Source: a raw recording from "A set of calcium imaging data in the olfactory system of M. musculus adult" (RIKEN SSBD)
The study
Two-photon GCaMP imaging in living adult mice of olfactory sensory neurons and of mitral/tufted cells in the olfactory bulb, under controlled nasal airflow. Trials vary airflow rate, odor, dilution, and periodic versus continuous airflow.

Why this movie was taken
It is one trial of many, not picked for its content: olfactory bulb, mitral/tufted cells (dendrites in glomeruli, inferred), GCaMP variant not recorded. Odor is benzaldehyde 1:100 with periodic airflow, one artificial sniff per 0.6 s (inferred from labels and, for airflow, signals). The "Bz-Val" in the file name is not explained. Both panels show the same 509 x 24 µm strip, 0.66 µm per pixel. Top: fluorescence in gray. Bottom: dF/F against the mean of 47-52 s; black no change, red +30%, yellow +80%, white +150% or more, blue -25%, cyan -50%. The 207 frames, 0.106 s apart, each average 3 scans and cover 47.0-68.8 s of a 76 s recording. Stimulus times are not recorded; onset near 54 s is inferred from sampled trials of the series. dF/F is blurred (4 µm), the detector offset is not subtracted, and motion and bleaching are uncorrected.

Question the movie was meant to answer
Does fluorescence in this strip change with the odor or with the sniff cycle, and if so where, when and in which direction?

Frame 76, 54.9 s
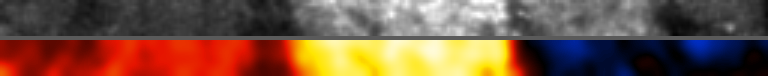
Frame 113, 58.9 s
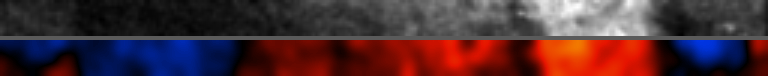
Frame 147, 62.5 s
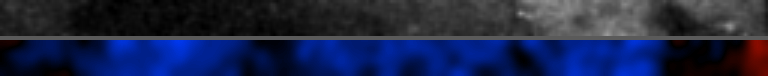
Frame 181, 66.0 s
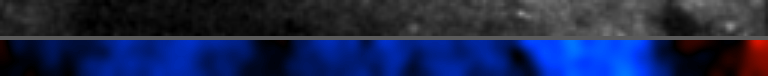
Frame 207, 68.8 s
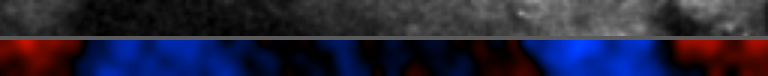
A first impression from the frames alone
One glomerulus flips from brief excitation to lasting suppression and loses its sniff rhythm beyond the probable odor. Seen: this block is raised about 30% at 54.9 s, is still raised at 55.0 s, is below its baseline mean by 55.4-55.7 s, and stays about 10-14% low with almost no 0.6 s rhythm to 68.8 s. Neighbors keep pulsing after 61 s. Known: suppressed mitral/tufted responses often accompany reduced glutamate input, and lateral inhibition can also lower firing. Inference: a fast excitation was followed by inhibition or by loss of sensory drive that outlasts the stimulus by at least 7 s, longer than simple GABA-A inhibition would predict. Light scattered from the very bright middle could explain part of the first rise, although the gap between them rose less.

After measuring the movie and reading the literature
Brief odor burst, then lasting silence, one glomerulus
In one trial in one mouse, one odor-processing unit in the olfactory bulb lit up for about a third of a second when benzaldehyde arrived, then dimmed and lost about 90% of its sniff-by-sniff pulsing until the clip ended, which was more than 7 seconds after the odor seems to have stopped.

What could not be tested comes first: there is one trial, no clean-air or repeat movie, no stimulus clock and no image of sensory input. Cause and generality are therefore open.

Mitral/tufted dendrites in a glomerulus often pulse with each sniff even without odor. Here one block about 93 µm wide pulsed at 6.3%, about 0.18 s behind most of the strip. When odor arrived it rose to +31% at 54.9 s, beginning in the same frame as the intensely responding middle, and was below baseline 0.4 s later. It was uniform across the block, twice that of the gap nearer the middle, already falling while that gap rose, and half a cycle off the block's own rhythm. Stray light may add to it: subtracting gap light leaves +17%.

The block then sank to -8, -11 and -13.6%, or -10.9% late after gap subtraction, in which case it deepens early and partly recovers. All 19 later cycles lie below all 12 before odor. Its own-phase rhythm exceeded 5% in 12 of 12 cycles before and 0.6% in 0 of 19 after. Rhythm added artificially was recovered, including the 2.3% expected if pulses merely shrank with the mean. A nonlinear indicator near its floor could still flatten pulses. Averaging, blur and lateral drift cannot account for the change; an axial shift was not testable.

The block is not alone. Of 7 other regions, 5 kept at least 83% of their rhythm; the weakly pulsing gap kept 14%, and the large right-hand glomerulus, excited during odor, kept 38% and fell to about -22% after 61 s. The joint change of several regions at 60.9-61.4 s suggests odor offset (inference). Then silence outlasts odor by over 7 s, unless odor lingers for a sensitive receptor.

Mechanism is untested. Suppressed M/T calcium nearly always accompanies suppressed glutamate (PMC8059884), which slightly favours reduced sensory drive. Post-odor suppression is argued to need more than sensory neuron inhibition (PMC13066794), and duration does not rule out sustained GABAergic inhibition.

The probable source paper could not be read, and the file name suggests it may plot this trace. Biphasic responses are known (3.5% of glomerulus-odor pairs for glutamate), as is suppression lasting seconds after odor (the nearest paper). What remains is their combination with loss of one glomerulus's sniff phase, in one block: a new example of a known kind and a lead, not an established effect.

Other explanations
1. Scatter from the middle makes the first rise. Against: frame 76 is +28 to +34% in each of 7 full 20-px columns, the nearer gap +14%; the block falls while gap and middle rise to frame 78. Subtracting gap light leaves +17% at frame 76, though negative by frame 77. Spill may supply part; as sole cause about 5%.
2. Ordinary sniff peak: three times the largest earlier peak and half a cycle off phase. Under 3%.
3. Motion, focus or bleaching: onset within 0.5 s, flat before and after, sub-pixel lateral drift. Axial shift untested. About 4%.
4. Indicator floor: proportional scaling with the 63% fall would leave about 2.3% rhythm, which the control shows would be detected; modulation depth above display black fell from 0.29 to 0.09. So linear scaling is rejected, but a nonlinear indicator could flatten small pulses. As contributor about 40%; a real calcium fall is still required.
5. Odor lingers after valve closure: not excluded, about 25%; R and far field switch sharply at about 61 s.
6. Lasting GABAergic inhibition: untested; duration alone does not exclude it.
7. Spontaneous pause: only 7 s before odor are in the clip, so spontaneous pauses elsewhere are untested; onset with the odor makes coincidence unlikely (about 3%).

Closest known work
Nearest: PMC13066794 (opened, passages): two-photon M/T glomeruli in mice; post-odor patterns last seconds to tens of seconds and ON responders are suppressed after odor. Same: suppression outlasting odor; R fits directly. Differs: this block is briefly excited, then suppressed both during and after odor; loss of one glomerulus's sniff phase was not in the passages read. That combination, in one block, is all that is left as possibly new.

PMC8059884 (opened, passages): glutamate on M/T dendrites; biphasic in 3.5% and pure suppression in 7.2% of glomerulus-odor pairs. Same response type; suppression scored only to 0.5 s after odor.

PMC8578712 (opened, passages): M/T suppression persists under GABA-B block and is eliminated by added APV+NBQX. Mechanism only.

PMC11908152 (opened, passages): M/T glomeruli with benzaldehyde among the odors; higher concentration generally drives more suppression.

PMC6597857 (opened, passages): inhalation-linked suppression in 9% of mitral and 2% of tufted cell-odor pairs.

PMC13116878 (opened, passages): glomerulus-specific basal activity partly driven by nasal airflow.

PMC7335155 (opened, passages): antagonistic and inhibitory odor effects in sensory neurons.

PMC6397952 (opened, passages): no match found.
PMC5719977 (not opened): M/T adaptation to background odor, abstract only.

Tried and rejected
Scatter as sole source of the rise, an ordinary sniff peak, lateral motion, duplicate frames, saturation, slow recovery and proportional scaling of rhythm with mean were measured and rejected. A first registration script failed on an argument and was rerun. Pre-odor drift, suspected from blue blocks at 51-54 s in the stills, is sampling near the trough of this block's shifted rhythm: slope 0.08 %/s. The first reader's claim that 7 s exceeds GABA-A inhibition was not accepted, since interneuron firing can persist. The first reader's 'neighbors keep pulsing' was narrowed to 5 of 7 regions.

Processing: three-scan averaging still gives about 5.7 frames per 0.6 s cycle and the 4 µm blur is far below 93 µm, so neither could create the loss; the gray panel, which has its own light smoothing, shows it too. The undeducted offset shrinks the drop but does not create it. The excerpt cannot show whether recovery follows after 68.8 s or pauses occur before 47 s.

